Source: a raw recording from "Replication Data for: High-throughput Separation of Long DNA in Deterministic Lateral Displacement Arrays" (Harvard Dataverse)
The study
The authors pump stained, purified DNA of different lengths through PDMS micropillar arrays (deterministic lateral displacement, a size-sorting method) and record where across the array the DNA leaves, varying DNA length, concentration and flow speed. There are no cells or enzymes; motion is passive transport.

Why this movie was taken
It is one of a series on phage lambda DNA (48.5 kbp) at a lower and a higher concentration and several pressures. Here: 117 µg/mL (about 1.4 times the overlap concentration), 500 mbar, mean speed in the gaps about 3600 µm/s, buffer 5x TE with 3% beta-mercaptoethanol plus Pluronic, 22 °C. Single view of the array outlet region, 10x, 1.6 µm/pixel; pillar pitch about 18 µm, gaps 2.8 µm, row shift 1/50. Sample enters along one side, next to DNA-free buffer; flow is inferred to run bottom to top. Grey is widefield fluorescence of YOYO-stained DNA; pillars are unstained. 220 consecutive frames, 101.7 ms apart (exposure 100 ms), cover 18.82 to 41.10 s of a 60 s recording; flow start is unknown. DNA crosses many pillars per frame, so it is motion-blurred and apparent pattern motion may be aliased. Light smoothing, fixed contrast, gamma 0.7; brightness is not comparable between movies.

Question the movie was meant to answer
How is the DNA distributed across the array width at the outlet under these conditions, and does that distribution change over time?

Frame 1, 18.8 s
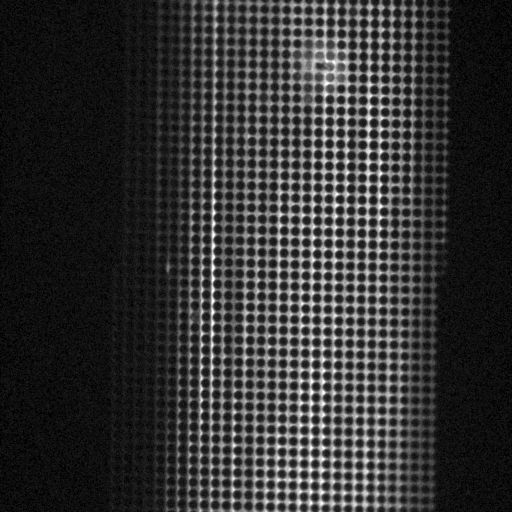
Long, flexible lambda DNA coils are being pushed through a tilted lattice of pillars. In standard deterministic lateral displacement, small objects zigzag along with the flow, while objects above a critical size are bumped along the pillar columns, which here lean toward the buffer side by about 1 in 50. The usual rigid-sphere formula [PMC7770818] puts the critical size near 0.6 µm, below the roughly micrometre width of a relaxed lambda coil, so intact coils might be expected to bump. At this speed, however, shear in the gaps should stretch chains faster than they relax. Above overlap, neighbouring coils also begin to interpenetrate, making the liquid viscoelastic. The experiment asks whether displacement stays orderly at the outlet.

At the first frame, flow is already delivering DNA, which is widely dispersed: YOYO signal fills the gaps across more than twenty columns. Toward the presumed sample side it thins over the last six or seven columns before stopping at the wall, as some displacement away from that wall would leave; on the other flank it fades toward DNA-free buffer. Within this band, DNA is uneven. One narrow lane near the buffer-side flank is especially rich and follows the columns for much of the view, while broader enriched lanes lie deeper inside. A hazy bright patch among the downstream pillars may be trapped DNA or a lattice defect. One blurred exposure cannot show whether these lanes are stable or fluctuating.

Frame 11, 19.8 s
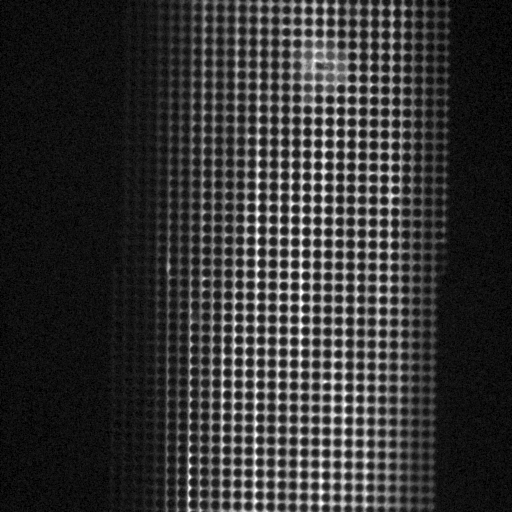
DNA is now shown to reach the outlet in unsteady lanes. The rich lane near the buffer-side flank is carried out within two or three tenths of a second, a band several columns wide then fills the middle, and by 19.8 s narrower lanes occupy other columns. The overall envelope barely moves, so the fluctuation redistributes DNA within the stream rather than widening it. Bands cross the view at about 1.6 mm/s in the core and 1.9 mm/s near the flank, slower than the 3.6 mm/s quoted for the gaps because liquid slows in the wider pores. The visible liquid is thus replaced in about half a second, and these are successive concentration bands arriving from upstream, not one lane sliding sideways. Overlapping, stretched coils could generate such bands through elastic instability; uneven feeding is an alternative.

One bright object streaks along the far, DNA-poor edge, first upstream and then downstream, confirming the flow direction. It follows one column, covering about 240 µm in one exposure (2.4 mm/s) and then about 415 µm (4.1 mm/s) once the wall steps in and its column becomes the outermost. DNA-poor liquid therefore moves faster than the DNA-rich stream, as expected if DNA raises the local viscosity. The object is probably a DNA aggregate, or another large particle, bumped fully across. The hazy patch stays put, favouring trapped DNA or a defect.

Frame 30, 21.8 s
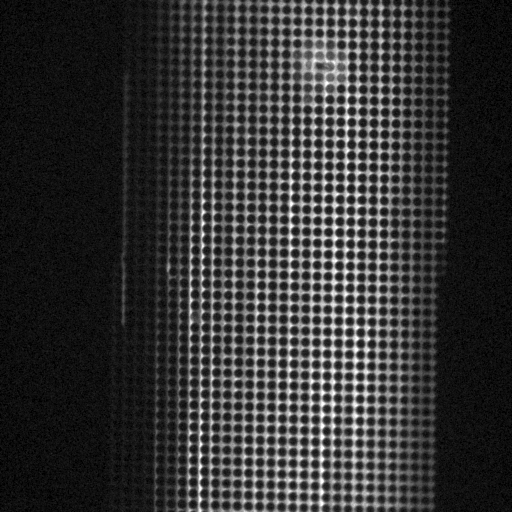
The stream keeps reorganising internally while its outline holds, so unsteadiness now looks like a sustained feature of this flow rather than a brief disturbance. Over two seconds, DNA-rich lanes near the fading flank and a broader enriched core each change columns. By 20.9 s the core dominates; by 21.8 s a pair of rich lanes again runs along the flank through much of the view. Flank enrichment thus comes and goes, without a clear rhythm at this sampling. Overlapping chains repeatedly stretching and recoiling upstream could do this, though at only 1.4 times overlap they are hardly entangled and pulsed feeding is not excluded; the roughly constant envelope argues against a large shift in the boundary between DNA and buffer.

Another bright object crosses the DNA-poor edge at 21.8 s, streaking about 400 µm along a column. A second fast, column-following object suggests that rare large particles, probably DNA aggregates, travel in bump mode while most DNA remains broadly dispersed. The hazy patch stays fixed.

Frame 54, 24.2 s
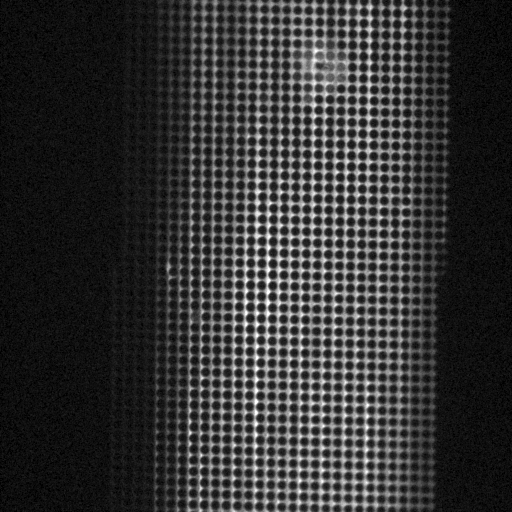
The DNA keeps arriving in short-lived concentration bands while its overall spread holds, even though the liquid in view has been replaced about five times since 21.8 s. The paired rich lanes near the fading flank weaken, though the upstream flank regains some signal at times. Inside the stream, enrichment moves between columns: one lane stands out at 23.0 s, several share the core at 23.8 s, and by 24.2 s the richest lanes lie closer to the buffer-side flank. No steady direction or rhythm is apparent, which suits viscoelastic fluctuations of overlapping DNA better than regular feed pulses, although irregular feeding remains possible.

The hazy patch stays anchored, but the bright pattern around its pillars changes as DNA-rich lanes reach it. That fits passing DNA lighting up a fixed obstruction, perhaps a lattice defect, at least as well as soft trapped DNA deforming. A small bright spot also stays fixed at the fading flank, probably DNA caught on a pillar. The moving lanes are not tied to either site, so these obstructions alone are unlikely to cause the unsteadiness.

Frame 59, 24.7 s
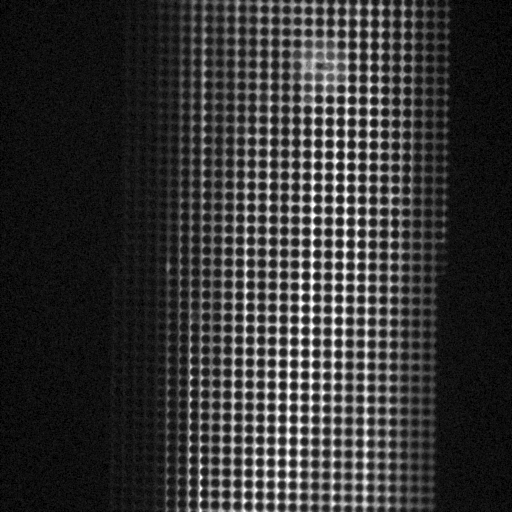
The DNA-rich material is being carried through as new concentration bands, and the core of the stream has shifted toward the sample-side wall. The lane that stood out nearer the buffer at 24.2 s gives way from 24.4 s, and by 24.7 s several richer columns run deeper in the stream, separated from a thin flank lane by partly depleted columns. The outermost upstream fringe also dims slightly, while the overall envelope hardly changes.

The flank lane is strongest near the upstream end at 24.4 s, then progressively farther downstream, reaching the outlet end by 24.7 s. That order supports passive transport of a band at roughly 2 mm/s, in line with a half-second replacement of the liquid in view. Instability of overlapping, stretched chains still fits, without excluding irregular feeding. The bright patch stays anchored.

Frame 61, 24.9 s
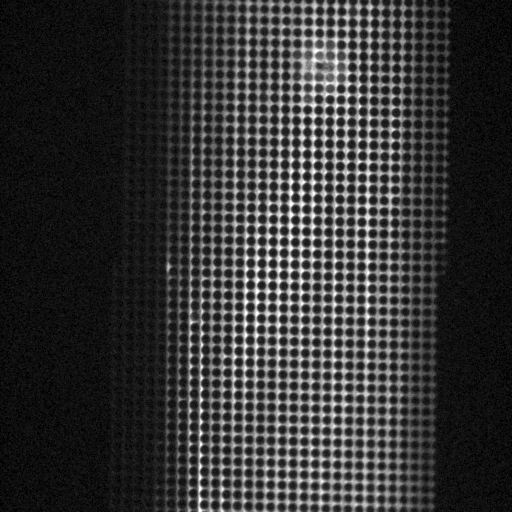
The supply reaching this view has changed again: a new DNA-rich lane is being carried in along the buffer-side flank while the enriched core ahead of it moves toward the outlet. The earlier flank lane fades from the outlet end. In its place, one column near the fading flank brightens first at the upstream end, and the bright stretch lengthens downstream until it spans about a third of the view by 24.9 s. The departing core is oblique: its leading part lies toward the sample side and its tail nearer the buffer, so deep columns enrich first and columns closer to the flank slightly later. Behind it, upstream columns become more uniform. The overall envelope holds.

The oblique shape need not mean that DNA crosses columns here, because each column simply carries its own part of the batch downstream at about 1.5 mm/s. Successive batches with different lateral profiles still suit upstream viscoelastic fluctuations, without excluding irregular feeding. The anchored patch brightens around one pillar as the core reaches it, consistent with passing DNA.

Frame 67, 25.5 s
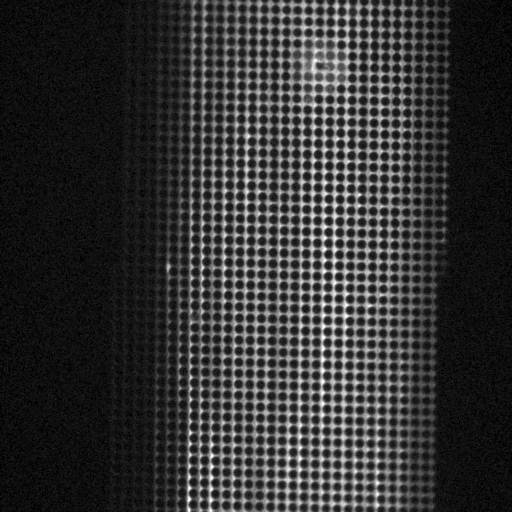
The DNA-rich band seen entering along the buffer-side flank has now been carried to the outlet, and differently arranged DNA is arriving behind it. The flank band's diffuse front passes midway by 25.1 s and nears the outlet by 25.3 s; by 25.5 s the outlet profile rises sharply at one column, where it had faded gradually. Meanwhile the earlier core leaves, enrichment returns deeper in the stream and narrows to a few columns midway, and a fresh pair of flank lanes enters upstream.

The front moves at about 1.7 mm/s and the tail at about 1.2 mm/s, so the view is replaced in roughly half a second. Lanes keeping to columns do not prove bumping: with a 1/50 row shift, zigzagging DNA would drift by only about one column here. Their coherent passage places the patterning mainly upstream, probably through instability of overlapping, stretched chains, though irregular feeding remains possible. The anchored patch's bright detail changes as this DNA passes.

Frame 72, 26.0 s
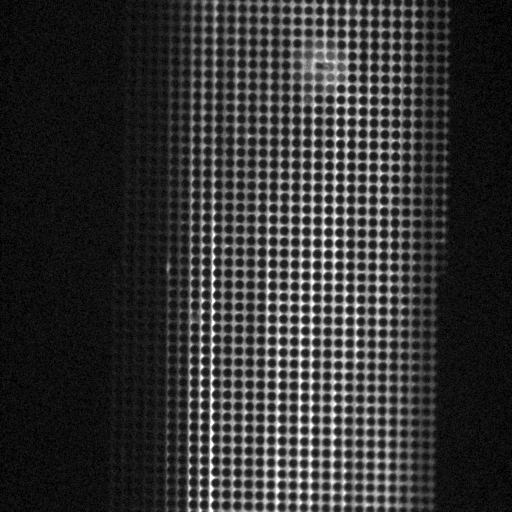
The upstream supply has settled for about half a second on a split stream: one strongly DNA-rich lane near the buffer-side flank, with milder enrichment beside it, and a broad core, with partly depleted columns between them. The paired flank lanes that were entering at 25.5 s advance until one reaches the outlet by about 25.9 s. Enrichment then concentrates in the inner lane, still fed upstream at 26.0 s, while its outer partner weakens. The narrow core lane also leaves, replaced by a wider core, and the outlet's sharp step softens again as the envelope holds.

Both features travel at roughly 1.5–1.8 mm/s, so the view still turns over in about half a second. Depleting one set of columns while enriching neighbours suits lateral reorganisation of overlapping DNA upstream, but uneven feeding remains possible.

The anchored patch brightens as the core lane passes through it, then dims by 25.9 s, as expected from passing DNA.

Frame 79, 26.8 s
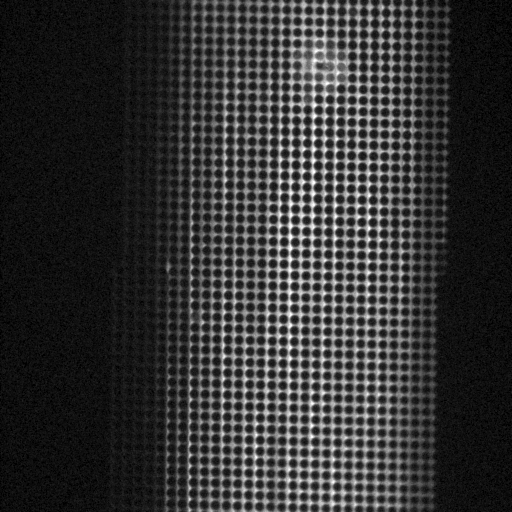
The split supply ends: the DNA-rich flank band is carried out, and a more even stream replaces it. The flank enrichment holds until about 26.2 s, then loses its upstream end. By 26.3 s its brightest stretch lies midway, and by 26.6 s what remains is mainly near the outlet. This trailing edge moves at about 1.6 mm/s, so lanes disappear as they arrived, by passive transport rather than by dissolving in place.

A thinner lane slightly deeper in the stream follows, and by 26.8 s the partly depleted columns have filled in, while the former flank lane's own column is now the poorer one. The richest core stretch lies midway, with more uniform DNA behind it. The rich flank lane was fed for about 0.8 s, longer than the half-second the liquid takes to cross the view, so upstream conditions held it in one column for a time. Lateral mixing of overlapping DNA upstream could then refill depleted columns, but a changed feed could too. The steady envelope still argues against the buffer boundary shifting. The bright patch remains anchored.

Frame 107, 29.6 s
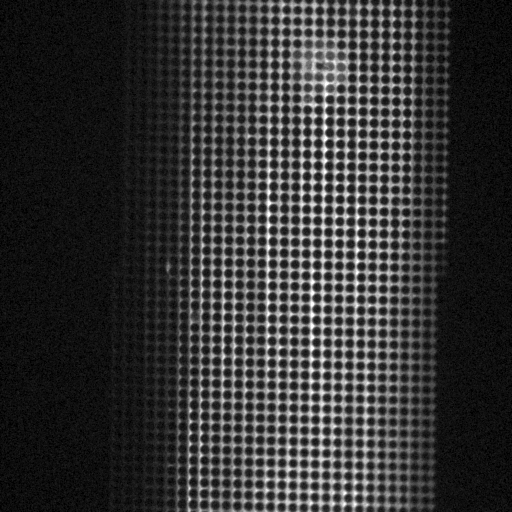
The stream goes on alternating between flank-rich and core-rich supply through five or six turnovers of the view, without settling into a fixed profile. Enriched flank lanes enter again from 27.3 s and keep being fed until about 28.5 s. By 28.7 s a narrow lane a few columns inside the flank occupies the downstream half, and by 29.1 s it has left. Its front and tail both crossed at about 1.7–1.9 mm/s, confirming a turnover near half a second.

By 29.6 s enrichment is mostly in the core, as several thin lanes, each holding to its columns for only part of the view. Such broken threads are probably finite batches of DNA-rich liquid arranged upstream, where overlapping chains may stretch and recoil; irregular feeding could do the same. The outermost upstream fringe is dimmer than at 26.8 s, but the overall envelope holds, so DNA still leaves across the same width. The bright patch stays anchored while its bright detail changes with the DNA passing it.

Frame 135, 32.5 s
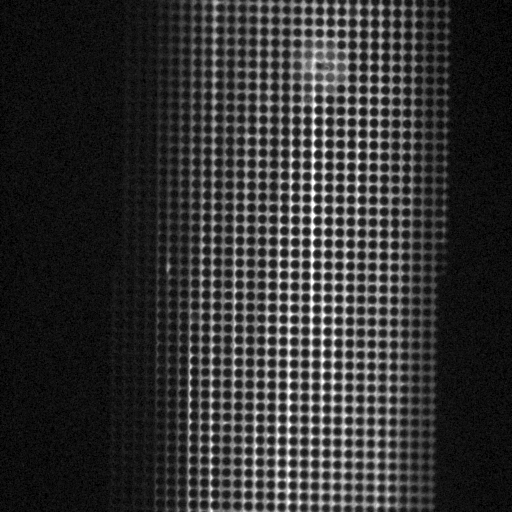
The DNA completes another flank-to-core swing, over about six turnovers of the view. By 30.5 s enriched lanes return near the buffer-side flank. They are strongest near the upstream end at 31.0 s, and one a little deeper dominates the upstream half by 31.9 s. By 32.5 s the flank has weakened and one narrow core lane holds to a column for about 450 µm, with its upstream continuation two columns closer to the buffer. That offset suggests successive batches rather than one sliding lane.

The faint upstream fringe regains a little signal after its dimming at 29.6 s without reaching farther toward the buffer, and the main envelope holds. Instability of overlapping chains still fits, and irregular feeding is not excluded.

The core lane is only now running into the anchored patch, so whether it emerges beyond cannot yet be seen.

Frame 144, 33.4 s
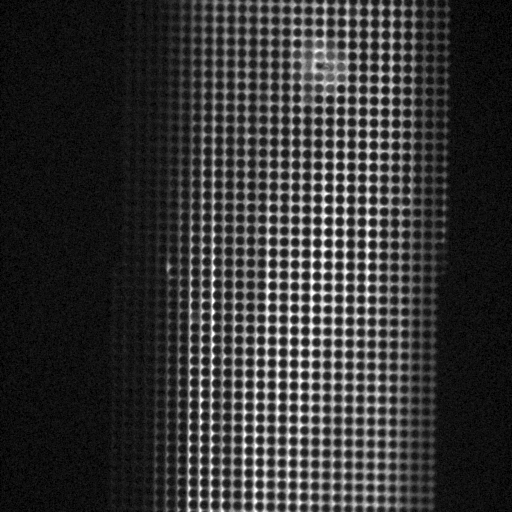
The DNA supply passes through a more even phase and then returns to the split arrangement of 26.0 s: rich lanes along the buffer-side flank, a broad enriched core and partly depleted columns between them. The narrow core lane breaks up by 32.7 s, and shorter lanes occupy other core columns until about 32.9 s. The core is more uniform at 33.1 s; then flank and core both enrich from upstream. By 33.4 s the new core has a sharp buffer-side edge, while DNA nearer the outlet is still more even. Its front covers very roughly 140 µm between 33.3 and 33.4 s, about 1.3 mm/s.

The split therefore recurs, but irregularly. Overlapping chains sorting into similar lanes upstream could explain this, as could uneven feeding. The overall envelope holds.

The old core lane reaches the anchored patch weakened. It was also fading along its length, and the patch's steady light would mask contrast there, so interception is not shown. The patch's bright detail outlines part of one pillar, as DNA flowing round a fixed obstruction could.

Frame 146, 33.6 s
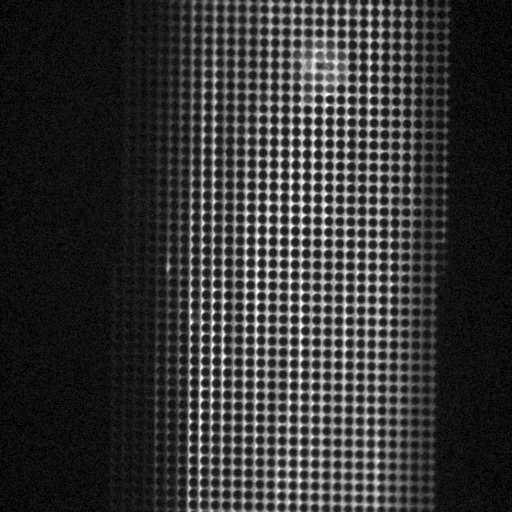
The split supply is already giving way to a fuller stream: the DNA-rich core is carried toward the outlet, and the material behind it fills the depleted columns beside the flank. The core's diffuse front advances about 130 µm by 33.5 s, roughly 1.3 mm/s, and reaches the bright patch by 33.6 s. The batch is oblique, like the one at 24.9 s: behind the core's sharp buffer-side edge, enrichment lies one or two columns closer to the buffer. Similar enrichment was already present near the upstream end at 33.4 s, so this is probably a following part of the batch rather than DNA crossing sideways within the view.

The flank lanes also extend downstream and remain fed from upstream, while the core entering behind is more even apart from thin lanes. The overall envelope holds. Flank and core supply thus vary partly independently, which suits local rearrangement of overlapping chains upstream better than a uniform feed pulse, though laterally uneven feeding could do the same. The patch's bright detail changes again as the core arrives.

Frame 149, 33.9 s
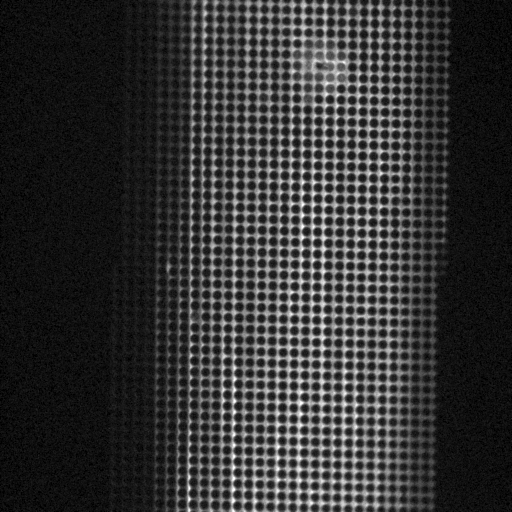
The DNA supply has switched again: the flank-rich batch is being carried out, a more even stream fills the middle of the view, and a new narrow lane is entering a few columns inside the flank. From 33.7 s the flank enrichment clears from the upstream end, and by 33.9 s its brightest remnant lies near the outlet. The new lane lengthens downstream until it occupies nearly the last-fed third of the view, advancing at about the bulk speed, so it too arrives by transport.

Upstream, one lane persists at the edge of the main stream, with less enriched columns between it and the newcomer. A stream that is rich in separate columns, each for only part of a second, suits overlapping chains clustering and dispersing upstream, although uneven feeding remains possible. The overall envelope holds.

The core batch has largely moved through, yet no distinct lane emerges beyond the bright patch; the batch was broad, so this does not show interception. The patch's bright detail briefly reaches round a neighbouring pillar. DNA-rich liquid streaming round a fixed obstruction would do this, as would soft trapped DNA pulled by the flow.

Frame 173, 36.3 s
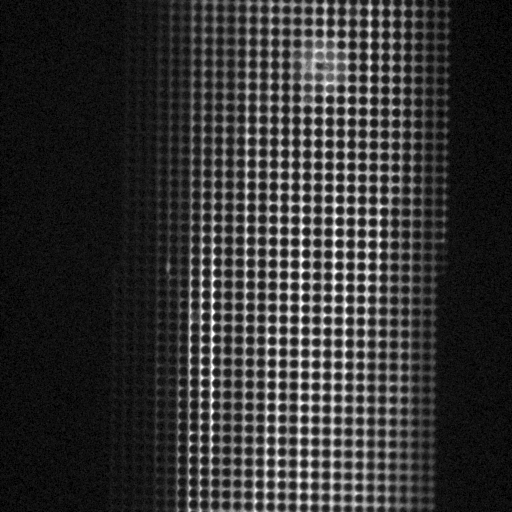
The DNA supply runs through another core-rich and flank-rich cycle over about five turnovers and ends in the split arrangement again. The narrow lane entering at 33.9 s is carried out by about 34.5 s. A second, stronger lane one column closer to the buffer enters at about 34.3 s, fills most of the view by 34.6–34.7 s and then leaves. By 35.1 s a broad core dominates instead. Flank lanes then strengthen in the upstream half, and by 36.3 s two or three rich columns border depleted ones, with an enriched core beyond.

The innermost flank lane keeps the same column from 35.5 to 36.3 s, longer than one turnover, and a brief gap separates its last two batches, so upstream is refeeding it rather than one batch lingering. Splitting thus recurs irregularly in similar columns, which suits a favoured upstream pattern in overlapping DNA, or uneven feeding. The faint upstream fringe dims, but the main envelope holds.

An enriched column seems to continue beyond the bright patch to the outlet, against complete interception. The patch's sideways extension is gone; its detail sharpens at 35.9 s as a rich column reaches it, then dims.

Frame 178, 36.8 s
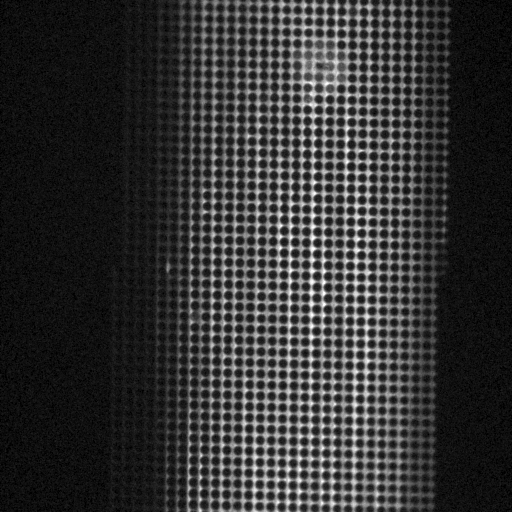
The split supply ends again: the flank-rich batch is carried out, and DNA that is spread more evenly across the stream follows. The innermost flank lane's upstream end moves from the upstream quarter at 36.3 s to past midway by 36.5 s, about 1.9 mm/s, typical of DNA near the buffer-side flank. A weaker flank batch follows but is faint by 36.7 s, while the formerly depleted columns fill.

By 36.8 s enrichment has moved to a few narrow core lanes midway, and fresh flank lanes are appearing at the upstream end. The flank and core thus change within one turnover, while the main envelope holds. Upstream regrouping of overlapping chains probably explains this, though laterally uneven feeding would look the same.

The bright patch's edge intensifies around 36.5–36.6 s, then dims, as expected from a passing DNA-rich batch. No distinct lane now emerges beyond it, so whether it intercepts any DNA remains open.

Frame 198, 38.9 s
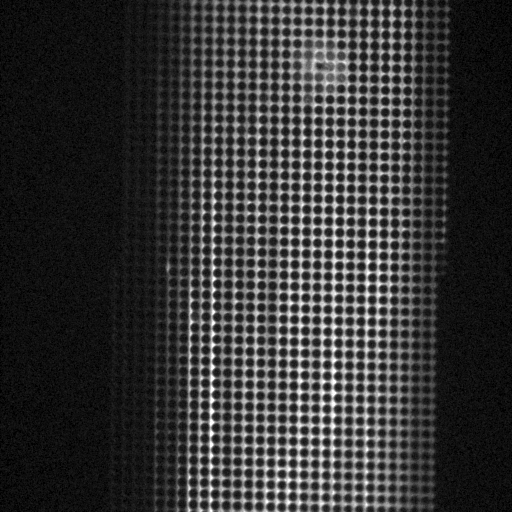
The DNA supply passes through about four more turnovers, swinging from flank-rich to core-rich and back to the split arrangement. Fresh flank lanes fill much of the upstream half by 37.5 s, but by 37.8 s several core columns dominate. From 38.1 s depleted columns again separate flank from core, and by 38.9 s one lane, two columns inside the outer flank lane, runs for roughly 500 µm from the upstream end.

That lane's downstream tip gains only about 150 µm between 38.6 and 38.9 s, much slower than the bulk transport. The lane is therefore probably a succession of batches refed into the same column, rather than a single advancing front. The recurring split strengthens the case for a favoured upstream pattern in overlapping DNA, though laterally uneven feeding could also produce it. The main envelope holds.

The patch's bright edge again reaches round a neighbouring pillar. That extension is reversible, which suits DNA-rich liquid passing a fixed obstruction as well as soft DNA stretching and recoiling.

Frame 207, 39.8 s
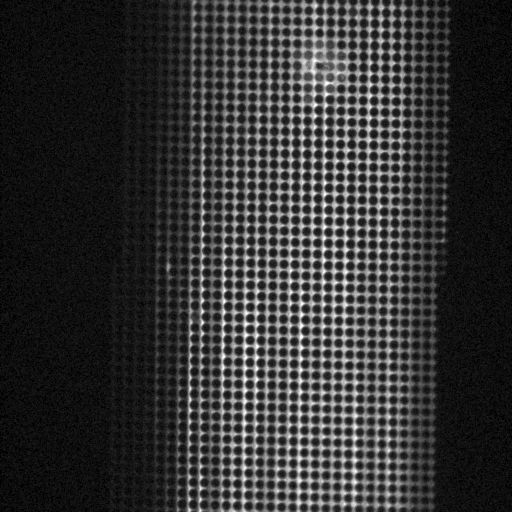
The split supply is carried out and a fuller stream follows: DNA that had been concentrated in flank lanes and core now occupies many columns between them. The inner flank lane's strongest batch stops being fed by 39.0 s and lies near the outlet by 39.2 s; weaker refeeding lasts until about 39.4 s, after which that column is left depleted. Upstream, depleted columns briefly persist beside the core; they travel toward the outlet and are largely gone by 39.8 s, when several separate lanes fill the upstream half. Short flank segments move at roughly 1–2 mm/s, consistent with a turnover near half a second.

The filling therefore arrives as new liquid, rather than by DNA crossing columns in view. Overlapping chains regrouping upstream probably set each batch's profile, though uneven feeding remains possible. The outlet again ends sharply at one buffer-side column, yet the main envelope holds.

The anchored patch brightens on its buffer-side edge as a core lane reaches it, and an enriched column lies beyond, further weakening complete interception.

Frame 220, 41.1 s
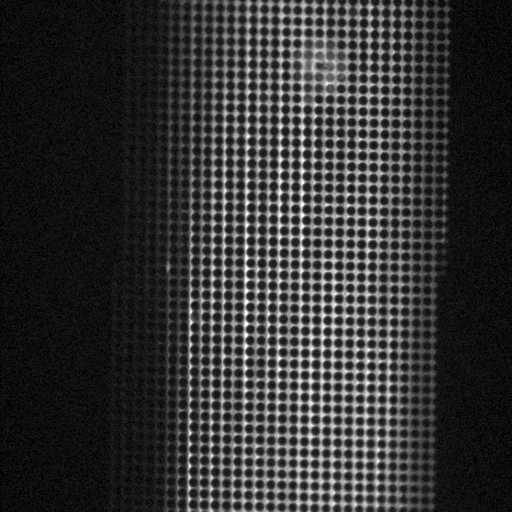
The DNA supply swings across the core for two to three more turnovers, so the stream ends as unsettled as it began. Enrichment shifts from the flank at 40.0 s to a lane deep on the sample side by 40.4 s, then back to a group of buffer-side core lanes by 40.7–40.9 s. That group is now being carried out. The trailing end of its innermost lane moves about 270 µm between 40.9 and 41.1 s, roughly 1.3 mm/s, and more even DNA with a thin flank lane follows. The outlet's sharp buffer-side step has softened again, and the bright patch has dimmed.

Over the recording, DNA leaves across a broad, nearly constant width, but its arrangement within that width fluctuates irregularly and without a visible trend. That is unlike steady bumping into one narrow stream. Elastic instability of stretched, overlapping chains upstream is a plausible cause, but this view alone cannot exclude uneven feeding; inlet views and the dilute sample at matched pressure would test it.

